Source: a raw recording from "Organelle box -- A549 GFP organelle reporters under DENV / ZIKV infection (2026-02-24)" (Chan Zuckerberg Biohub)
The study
Live A549 human lung adenocarcinoma cells, each well carrying one GFP-tagged organelle marker (MAP4, TOMM70, VPS35, ATG101, RAB11A or PEX3), were imaged in 3D every 6 h on a spinning-disk confocal under four conditions: two uninfected replicate wells, dengue virus and Zika virus. It is a systematic collection; this recording was not picked for what it shows.

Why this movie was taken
It is one of 9 PEX3 fields from dengue well C6; Zika (D6) and uninfected (A6, B6) wells were filmed alike, with the same fixed contrast. Left: GFP-PEX3, a peroxisome marker, as the archive's maximum projection, which may miss part of the cells' depth (gamma 0.7; brightest parts can saturate). Right: the same field in label-free phase, reconstructed from brightfield, one plane. Scale 0.352 µm per pixel. Four frames, at 0, 6, 12 and 18 h after the first; filming began an unstated few hours after virus was added, dose not given. No channel reports which cells are infected. Cells can move, divide or detach unseen between frames. Bleaching, drift and focus are uncorrected. Fields of one well may overlap and are not independent replicates.

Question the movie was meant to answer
Do the amount, brightness or arrangement of the peroxisome signal, or the cells' number and shape, change over 18 h in a dengue-exposed well, and does any change differ from that in uninfected wells?

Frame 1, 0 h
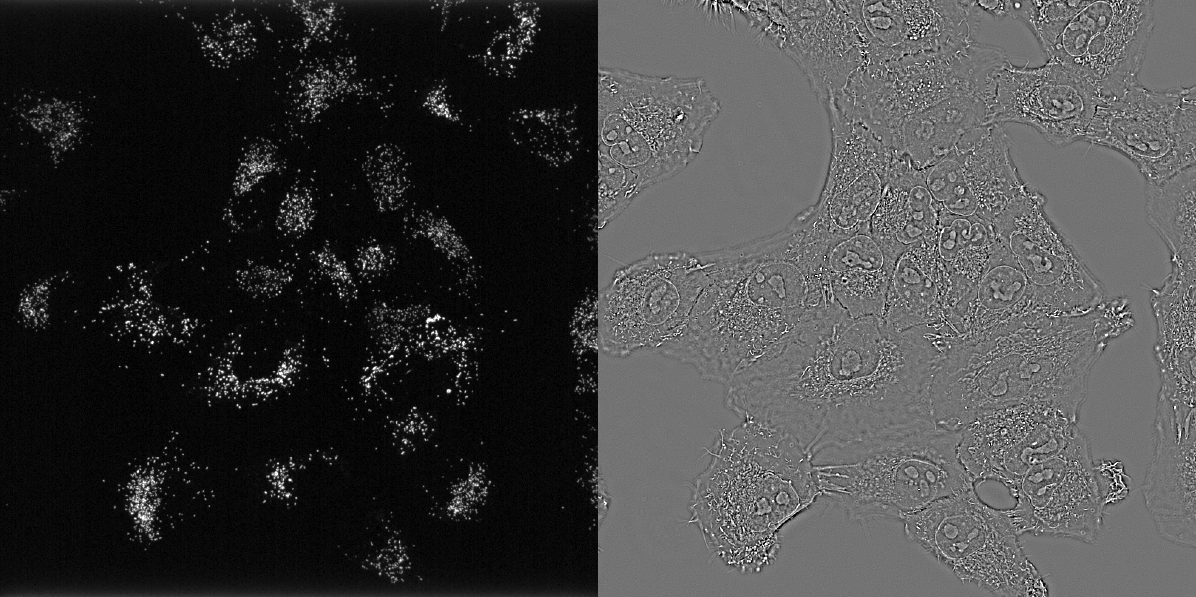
These A549 cells are lung epithelial tumour cells, each carrying a population of peroxisomes: single-membrane organelles that shorten very-long-chain fatty acids, help make ether lipids and handle hydrogen peroxide. PEX3 sits in their membrane and docks PEX19, the carrier that delivers new membrane proteins, so GFP-PEX3 reports where peroxisomal membrane is, not how active it is. Peroxisomes also carry some of the antiviral adaptor MAVS, and in other work dengue and West Nile capsid proteins bound PEX19 and peroxisomes became scarcer. The experiment asks whether anything like that happens here.

At this point the cells look healthy: they are spread flat in a cohesive island with open substrate around it, their nuclei and nucleoli are intact, and some free edges bear ruffles or thin fibres. Most peroxisomes are separate puncta gathered near the nucleus, with a few scattered outward and little diffuse signal between them, as expected if PEX3 is largely membrane-inserted. The broad central cell holds its peroxisomes in an arc around one side of its nucleus. Density and brightness already differ between neighbours, and one region has saturated clumps, perhaps clustered peroxisomes or excess marker. None of this identifies infected cells, and since virus was added hours earlier, this is not a pre-infection baseline.

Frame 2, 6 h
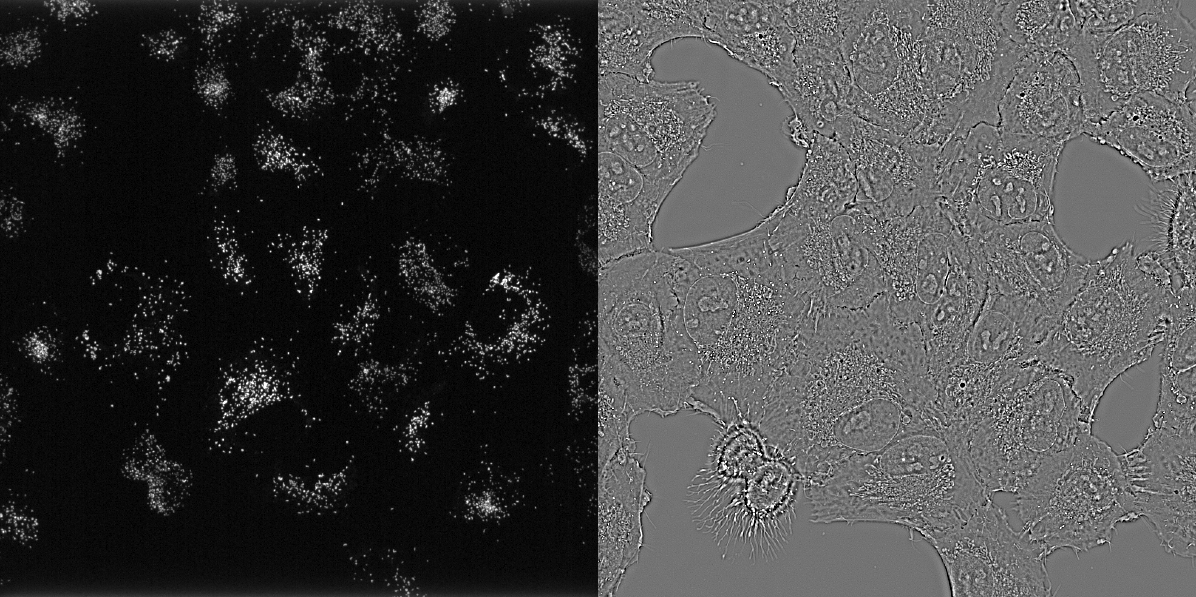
The cells keep growing and moving as an epithelial sheet: open substrate has shrunk from about a quarter of the field to just over a tenth as spread cells and new neighbours fill it, and I see no widespread rounding or detachment. At a free edge of the island a flat, spread cell has probably given way to a rounded pair, still tethered by radiating retraction fibres. This looks like a division finishing, although mitosis itself fell between frames. A second cell, cut off by the edge of the field, has also drawn back onto a fringe of such fibres, perhaps rounding for division too. Peroxisome puncta occupy both lobes of the pair, as expected if each daughter inherits part of the pool. They are roughly half as bright as in the flat cell before; rounded cells in uninfected wells are also dim, so rounding itself, perhaps by lifting peroxisomes out of the imaged depth, explains this better than infection.

Elsewhere peroxisomes remain discrete, with little diffuse PEX3 signal; detectable puncta rose by about a fifth, so there is no general loss. In what is probably the broad central cell, the arc has become a compact cluster on the other side of the nucleus, perhaps as microtubules and the nucleus repositioned. The saturated clump appears to persist, smaller, in a displaced cell, favouring a stable cell-specific trait. None of this points specifically to dengue.

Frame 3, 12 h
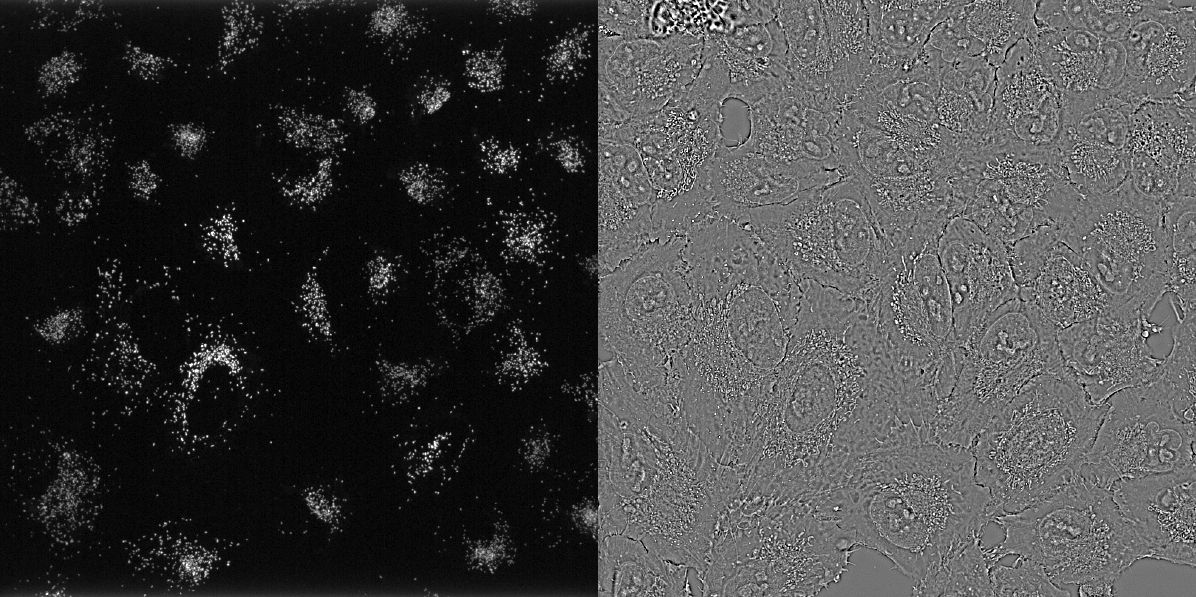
The cells have nearly closed their sheet: the large upper gap has shrunk to an oval hole about 11 by 17 µm and most other openings are filled, through spreading and probably some proliferation. The tethered rounded pair is gone and flat cells occupy its place, as expected if the daughters respread, though I cannot rule out displacement or loss. One raised cell, cut by the top edge, is probably dying: it is a mass of coarse blebs or vesicles, without the even outline of the earlier pair or of rounded cells in uninfected wells, and it resembles blebbed cells elsewhere in this dengue well. Its peroxisomes look sparse. Death of a single cell cannot be pinned on virus, since no signal marks infection.

Elsewhere peroxisomes remain abundant, discrete puncta with little diffuse PEX3 signal, and their detectable number rose by about a tenth, so there is no sign of general loss. In the broad central cell, they again curve around the nucleus, so their earlier compaction was reversible, probably as the cell and its microtubules reorganised. Several cells in the denser upper sheet hold compact perinuclear clusters, perhaps because crowding narrows their footprint. The saturated clump is no longer evident, which weakens my reading of it as a stable cell-specific trait. Growth explains most of this without invoking dengue; uninfected sheets close their gaps in the same way.

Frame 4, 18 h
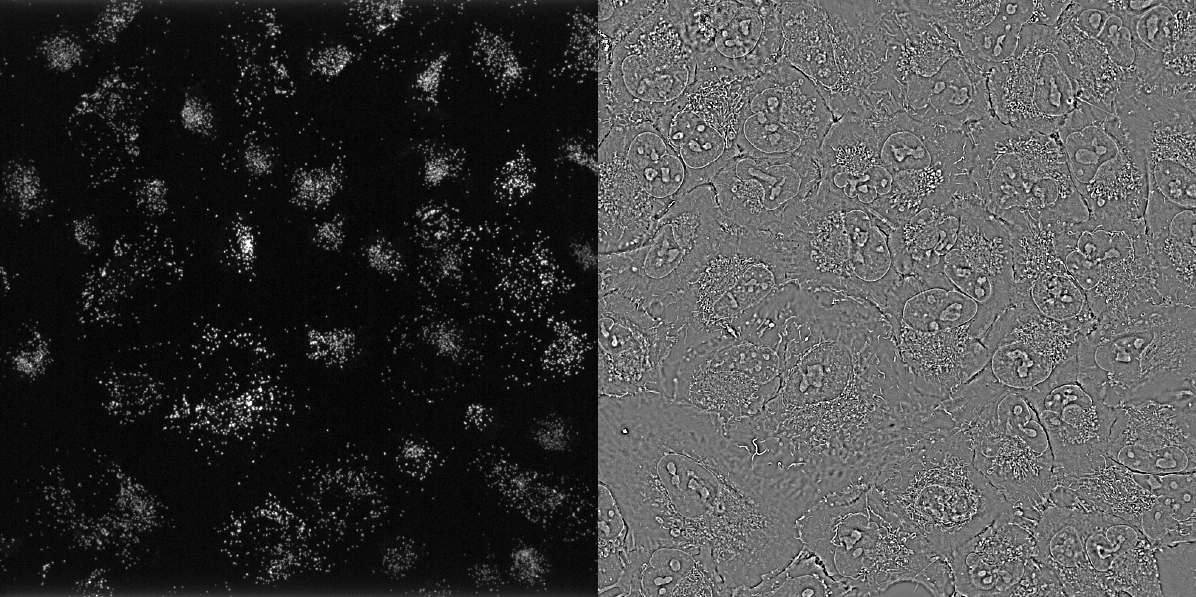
The cells have become a continuous, more crowded sheet: the oval hole has closed, only small openings remain at the field's lower margin, and nuclei have risen from roughly 26 at the start to about 45, probably through division plus some inward migration. Where the blebbed cell lay at the top edge, flat cells with intact nuclei now sit beside a small, coarse, partly out-of-focus patch. That patch may be its remains, which would fit death and removal better than a completed division, though displacement is possible. Nuclear rims and nucleoli stand out more, perhaps because cells are taller or the focal plane has shifted.

Peroxisomes remain abundant, discrete puncta, with no obvious diffuse PEX3. Detectable puncta are about 1.6 times the starting number, nearly keeping pace with the nuclei, so the pool per cell shows no large loss. In what is probably the broad central cell, they now surround the nucleus more loosely, densest on the side opposite the 12 h arc. In one small, brightly marked cell the change runs the other way: its scattered puncta have drawn into a dense, saturated patch beside the nucleus. Such opposite changes suggest ordinary repositioning as the cytoskeleton and nucleus move, rather than steady collapse.

So over 18 h this field shows growth, one probable cell death and no detectable peroxisome depletion. Uninfected fields show similar growth in cells and puncta; infection here could still be sparse, early or subtle.

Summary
A549 cells keep their peroxisomes as many separate, membrane-bound organelles, which in mammalian cells are moved along microtubules by motors [PMC5888202]. GFP-PEX3 marks their membrane, showing where they are but not how active they are. At 0 h the cells formed a spread island with open substrate over about a quarter of the field, and most peroxisomes lay near the nucleus. By 6 h the cells were filling the gaps, and a rounded pair held by retraction fibres probably marked a division finishing. By 12 h flat cells occupied that place, the sheet had nearly closed, and one blebbed cell at its edge was probably dying. By 18 h the sheet was almost continuous, with about 45 nuclei against roughly 26 at the start, through probable division and some migration; only a coarse patch remained near the blebbed cell's site. Peroxisomes stayed abundant and punctate throughout. In what is probably one broad central cell, they went from an arc (0 h) to a compact cluster (6 h), an arc again (12 h) and a looser surround (18 h), probably as its nucleus and microtubules shifted. I saw no widespread rounding or loss of cells.

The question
This movie answers the question partly. Within this dengue-exposed field, cell number and packing clearly rose. Detectable puncta rose about 1.6-fold, close to the roughly 1.7-fold rise in nuclei, so there was no large loss per cell, although crowded puncta merge and are undercounted. Arrangement changed within cells at every interval, without a shared direction, and signal between puncta did not rise. Modest brightness changes could be hidden by saturation, projection depth, focus and bleaching.

Three uninfected fields behaved alike: puncta rose 1.4- to 1.7-fold and gaps closed to about 2% or less. Two other fields of this dengue well rose about 1.3-fold and kept gaps of about 5 to 12%, so slower growth with dengue is possible, but the ranges overlap. Blebbed, probably dying cells appeared here and more often in one of those dengue fields; the uninfected fields held rounded cells, mostly smooth-edged, though one or two were coarse. These are few fields from one dengue and two control wells, infected cells are unmarked, and the first frame is hours after exposure. So no peroxisome difference is detected, and a small or late one is not excluded.

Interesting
First, peroxisomes look more compact in small, crowded cells and more scattered in broad ones (12 and 18 h). Crowding may narrow the microtubule array, which would confound any infection effect. Yet across this field the distance from a punctum to its tenth neighbour stayed near 4.3 µm while cells multiplied, so I am only weakly sure. Test by segmenting cells and relating peroxisome spread to cell area in all wells, then by plating uninfected cells at several densities.

Second, the broad central cell's peroxisomes repeatedly regrouped around its nucleus. This could reflect centrosome or nuclear movement rather than organelle turnover. I am fairly sure of the rearrangement if it is the same cell, but unsure of the cause; test by imaging every few minutes with microtubule and centrosome markers, with and without nocodazole.

Third, saturated clumps come and go: one at 0 h persisted, smaller, at 6 h and was not evident by 12 h, while at 18 h a different, small cell drew its puncta into a dense patch. They could be reversible clusters, peroxisomes awaiting pexophagy, or brightly expressing cells packing their organelles tightly. My confidence is low; test by frequent imaging with a second peroxisome marker and a lysosome marker.

